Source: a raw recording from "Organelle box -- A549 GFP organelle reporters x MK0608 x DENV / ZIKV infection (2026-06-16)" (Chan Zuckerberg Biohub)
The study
Live A549 human lung adenocarcinoma cells, each well carrying one GFP organelle marker and one mCherry virus reporter, are filmed with or without dengue or Zika virus, in the antiviral MK-0608 (blocks viral genome replication) or its solvent DMSO. Movies with this marker cover uninfected and dengue-infected wells, each with DMSO or 30 uM MK-0608.

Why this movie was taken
It is one of 9 fields from well A2, the uninfected, DMSO-treated control; fields may overlap and are not independent replicates. Top left: GFP-TOMM20 (mitochondrial outer membrane), a maximum projection that may not span the cells' whole depth. Top right: label-free phase, one plane. Bottom left: mCherry reporter pAL40, a dengue infection sensor; from general knowledge, such sensors are anchored in the endoplasmic reticulum and enter the nucleus when cut by viral protease. Bottom right: merge, GFP green, mCherry magenta. Spinning-disk confocal, 0.353 µm per pixel, 4 frames at 0, 6, 12 and 18 h after the first frame; cells can move, divide or detach unseen between them. Gamma 0.7, fixed contrast; bright parts can saturate. No correction for bleaching, drift or focus was added.

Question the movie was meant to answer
Without virus or drug, how do the cells, their mitochondria and the sensor signal look over 18 h, as a baseline for the other wells?

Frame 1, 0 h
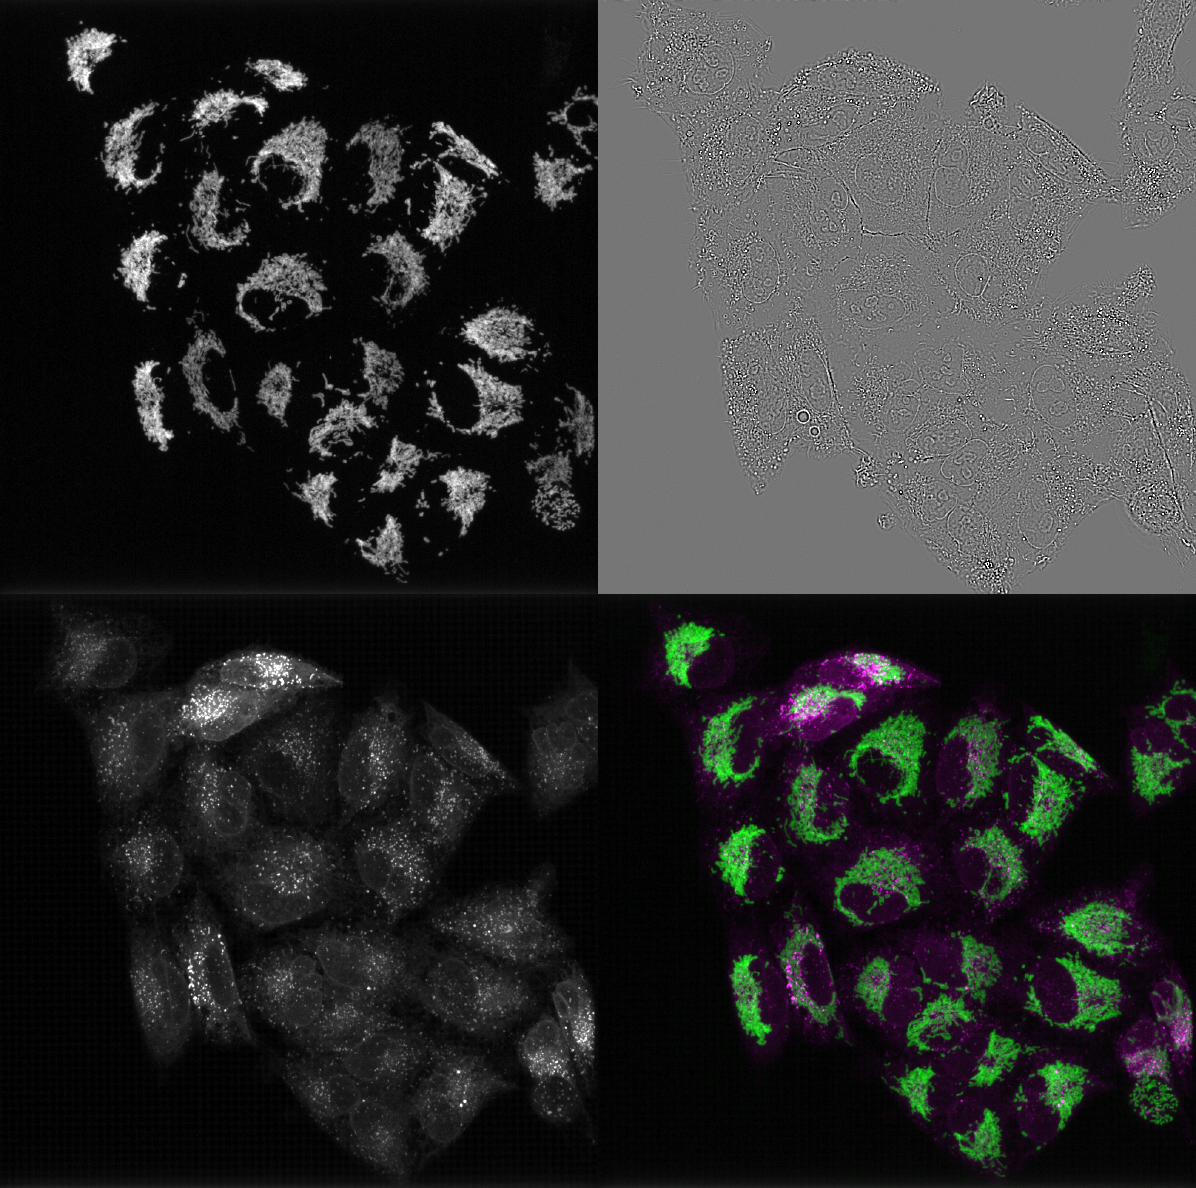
These A549 lung epithelial cells form a spread, cohesive island with free edges, and they are the baseline for what dengue and MK-0608 might change. Mitochondria import most of their proteins through the TOM complex, of which TOMM20 is a receptor, so GFP-TOMM20 outlines the network that supplies ATP and also hosts antiviral MAVS signalling. The sensor normally stays tethered to the ER, and viral protease would release it into the nucleus. With no virus here, any nuclear signal or mitochondrial remodelling over 18 h must come from the cells themselves, the reporter or the imaging.

At the start most cells look healthy and in interphase: they lie flat, and their mitochondria form dense tubular networks gathered as a crescent on one side of the nucleus, probably around the microtubule-organizing centre. The sensor gives a dim cytoplasmic haze, a faint rim around most nuclei that fits ER continuity, and perinuclear puncta. Nuclei already carry a haze about as bright as the cytoplasm around them, from ER above or below or a little free mCherry, so some nuclear signal is present without infection. The puncta are probably reporter in lysosomes, where mCherry stays fluorescent (PMC3931630), though aggregates are possible. Two adjacent cells at the free upper margin carry much more sensor, so expression varies too. One rounded cell has dispersed, fragmented mitochondria and lacks the nuclear rim its neighbours show, which fits nuclear-envelope breakdown in mitosis, although no chromosomes are labelled.

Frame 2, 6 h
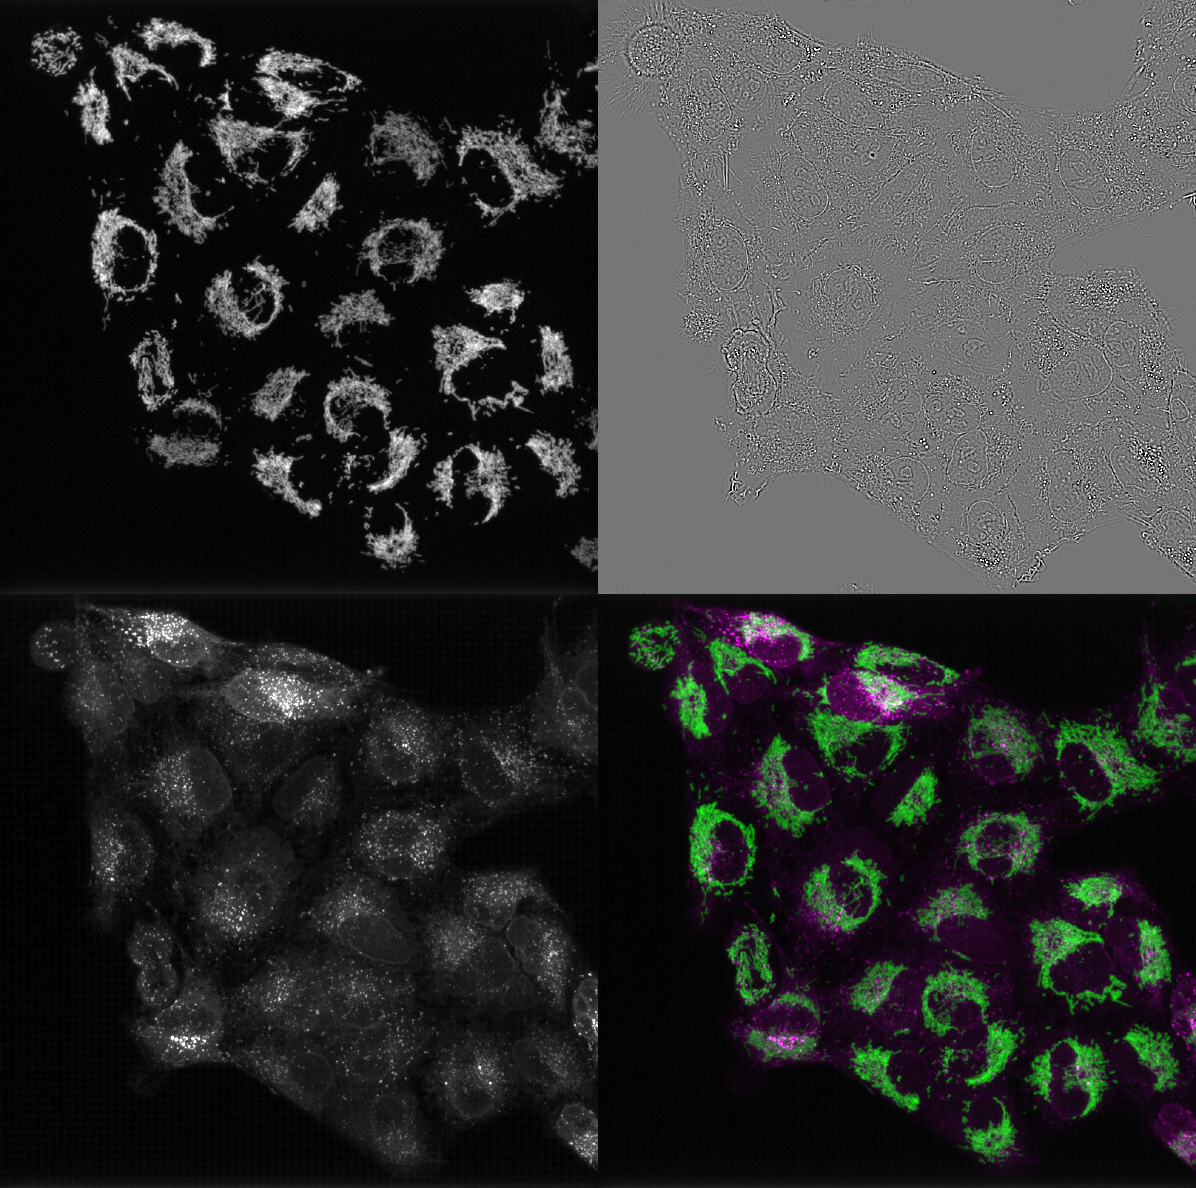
The uninfected epithelium is dividing as well as moving. On its left edge a cell is caught in cytokinesis: two near-equal lobes, about 30 µm from end to end, are joined by a waist roughly 11 µm wide, with blebs at the far pole of one lobe and a fibrous texture across the waist that is probably the spindle midzone. Sensor-free zones in the lobes are probably the separated chromosomes. The cell's mitochondria are elongated and run along the division axis through the waist, so both lobes receive some; in other human cells mitochondria also lie parallel during late cytokinesis (PMC4538849).

A second cell, at the island's upper-left corner, is round, ringed by thin retraction fibres, and its mitochondria are scattered fragments with no nuclear rim in the sensor. This fits an earlier mitotic stage, when fission normally shortens mitochondria for partition (in other human cells, PMC8186483), though no chromosomes are labelled to confirm it.

Cells also crawl and change neighbours: the thin contact with the upper-right cells has become a broad bridge, and cells cover about 76% of the field, up from 70%. The two sensor-rich cells at the upper margin are probably the same pair, now separated and accompanied by a dimmer cell. Six-hour gaps make most other identities uncertain.

In flat cells TOMM20 still marks tubular networks, some wrapping the nucleus. The sensor remains perinuclear and punctate, and the nuclear haze is no stronger than before.

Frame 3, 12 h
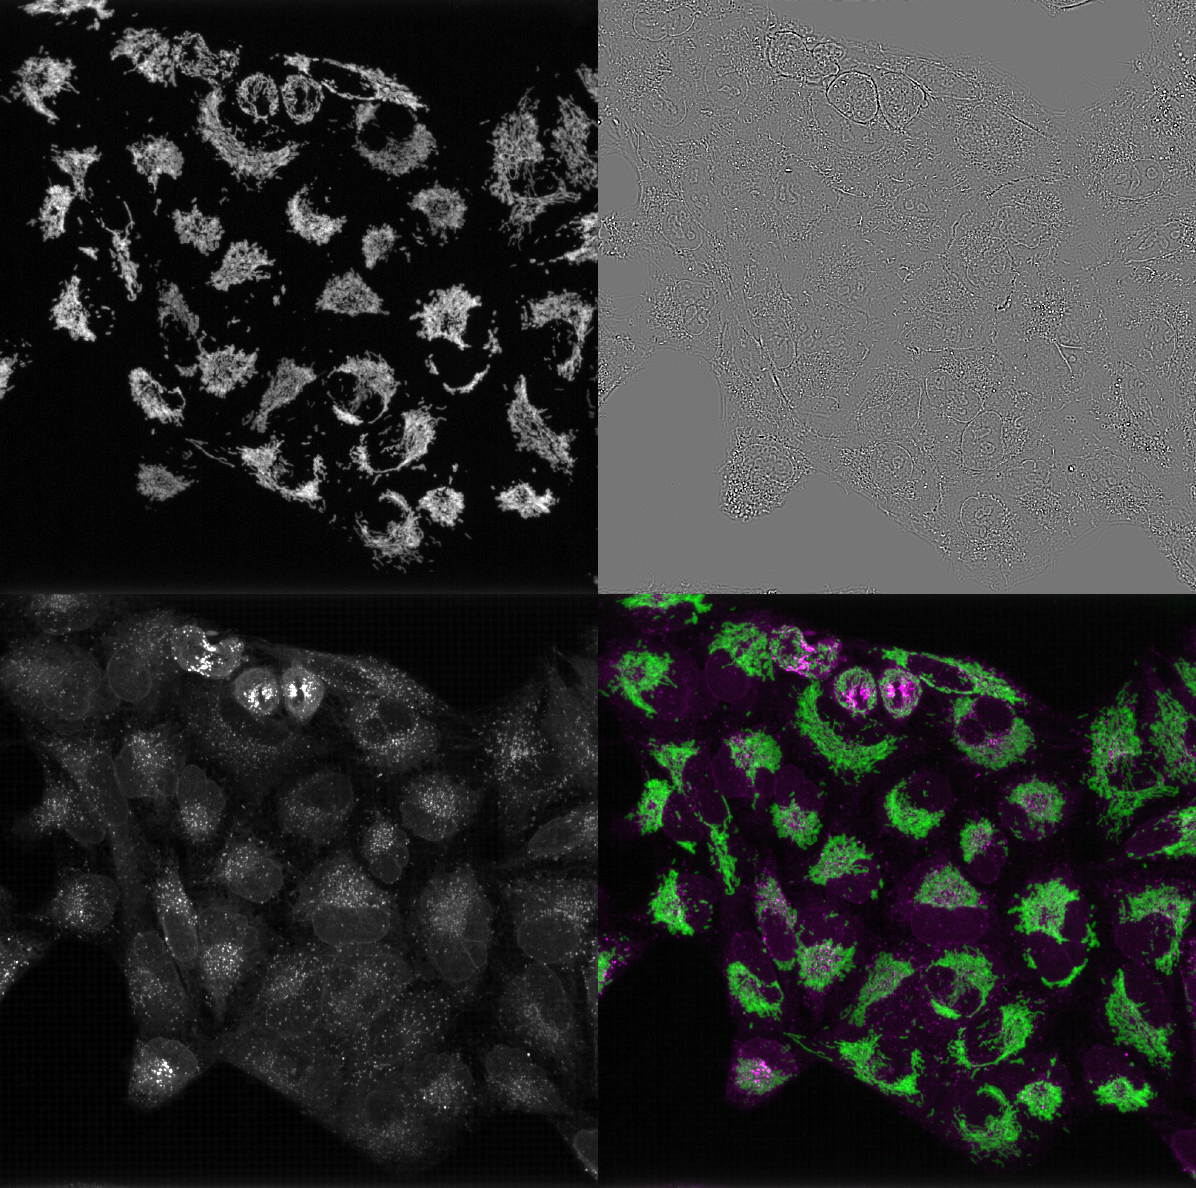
The uninfected epithelium is proliferating and filling space, with cells now covering about 84% of the field. At the upper margin, two round, equal-sized, sensor-rich cells now lie side by side where one flat sensor-rich cell lay, so they are probably its newly divided daughters. They are almost equal in area, about 200 and 215 µm², and each contains a narrow sensor-free slit parallel to their shared border, probably compact chromatin in a nucleus that is still reforming. Each has inherited mitochondria, mostly around the cell periphery, and sensor puncta crowded on both sides of the slit, with no bias toward the sister, which suggests both received a share of the lysosomes or aggregates. The neighbouring bright cell is contracted and lobed; it may also be dividing, although its lobes are unequal and stress is possible. Another sensor-rich cell, alone at the lower-left margin, has drawn in and looks contracted.

The rounded upper-left cell is gone and flat cells occupy that corner, and no furrowed cell remains on the left edge; both are consistent with mitotic exit and respreading but not proof of it. Cells have also filled the right-hand notch and extended the island leftward, by migration as well as division.

In many interior cells the mitochondria form compact juxtanuclear clusters, still tubular, perhaps because crowding leaves less spread area. The faint, even sensor haze over nuclei remains close to its earlier level and far from an infection-like nuclear signal.

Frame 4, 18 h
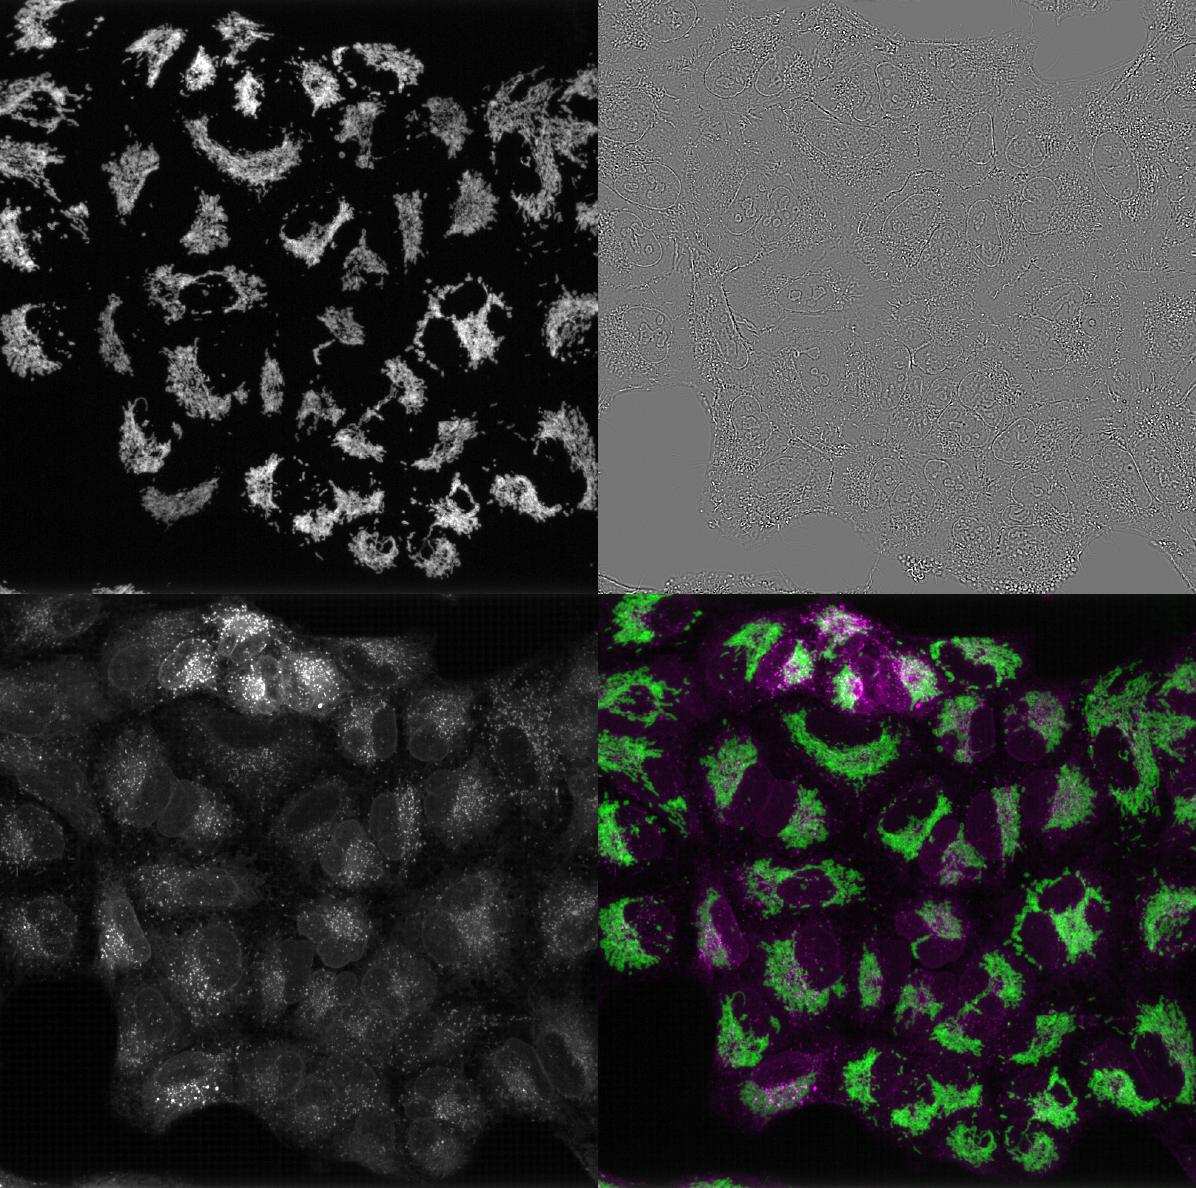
The uninfected epithelium continues to divide and pack cells into the gaps, and now covers about 91% of the field. Where two rounded daughters and a lobed neighbour sat at the upper margin, about four flat, sensor-rich cells now form a cluster, each with a compact mitochondrial mass. This supports mitotic exit and suggests that the lobed cell was dividing too, rather than dying. High sensor expression therefore probably passes through a lineage, making bright patches without virus. The patch also emits more total sensor signal than the original pair did, roughly 1.6-fold, so its cells probably kept making reporter rather than only sharing out what they inherited.

At the lower margin, two adjacent cells with similar small mitochondrial networks may be new sisters, though their division was not seen. The upper-right gap has narrowed, and the contracted sensor-rich cell at the lower-left edge has probably respread.

Mitochondria remain mostly tubular crescents or cages around nuclei; some look shorter and thicker, from fission, crowding or focus. Nuclei keep the faint sensor haze they had at the start, about as bright as the surrounding cytoplasm. An infected, solvent-treated well shows what cleavage looks like: by the same time its nuclei are nearly five times brighter than these and stand far above their cytoplasm. The haze, the puncta and division-linked mitochondrial changes are the background against which infected wells must be judged.

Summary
These A549 cells form a migrating, proliferating epithelium. GFP-TOMM20 outlines the mitochondria, and the sensor appears mainly as perinuclear puncta, probably lysosomal, with faint ER-like rims.

At 0 h, most cells were flat, with tubular mitochondria in crescents beside their nuclei. One round cell had scattered mitochondrial fragments and no nuclear rim. At 6 h, a cell on the left edge was in cytokinesis, with a furrow and mitochondria aligned through its waist, and a round cell with retraction fibres and fragmented mitochondria was probably earlier in mitosis. By 12 h, two round, sensor-rich cells lay together, probably new daughters. By 18 h, about four flat, sensor-rich cells occupied that margin, consistent with respreading after one or two divisions.

Meanwhile cells came to cover about 70, 76, 84 and 91% of the field, and roughly 29 cells became roughly 45, through division and arrival from outside the field. Scattered mitochondria in rounded cells fit mitotic partition, while tubular networks in flat cells fit interphase. DNA and lysosomes were unlabelled, so mitotic stage and puncta identity remain inferred.

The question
The movie answers this largely, for one field. It shows a viable, expanding culture: flat cells with tubular, juxtanuclear mitochondria dominate all four frames, with a furrowing cell at 6 h, a probable daughter pair at 12 h and a respread cluster at 18 h. Round or lobed cells with altered mitochondria at 0, 6 and 12 h show that such changes occur without virus.

The sensor stays mainly perinuclear and punctate and varies strongly between cells. A faint nuclear haze, about as bright as the surrounding cytoplasm, is present from 0 h and shows no steady rise. By contrast, nuclei in an infected, DMSO-treated field are nearly five times brighter by 18 h, so the sensor works and this haze is background. One field with 6 h gaps cannot give division rates, well-to-well variation or drug and virus effects; those need the other fields and wells.

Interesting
1. Puncta flank the new nuclei (12 h). In both probable daughters, sensor puncta crowd on either side of a sensor-free slit, with a little under half of their signal on the sister-facing side. In the furrowing cell at 6 h they are more dispersed. Lysosomes may gather around the reforming nucleus as interphase microtubules return. Confidence is low, from one pair and one furrowing cell. Test with LysoTracker, a DNA dye, a centrosome marker and minute-scale imaging.

2. Sensor-rich patch (0–18 h). Bright cells stay at the upper margin and probably multiply from two to about four, while their total sensor signal rises roughly 1.6-fold. Inherited high expression explains this better than inherited, slowly degraded mCherry alone. Confidence is moderate, because identities cross long gaps and the brightest parts saturate. Test by lineage tracking, sorting bright and dim cells, and measuring reporter copy number and mCherry turnover.

3. Mitochondria may follow spread area. The median footprint of mitochondrial networks here falls from about 490 to 320 µm² as cells crowd, while a large cell near the upper-right gap keeps an extended network. Two other fields of the same well also filled in without a steady fall, so cell-cycle stage or cell mix could explain it. Confidence is low. Test using micropatterns of fixed area, with volume imaging and a cell-cycle reporter.

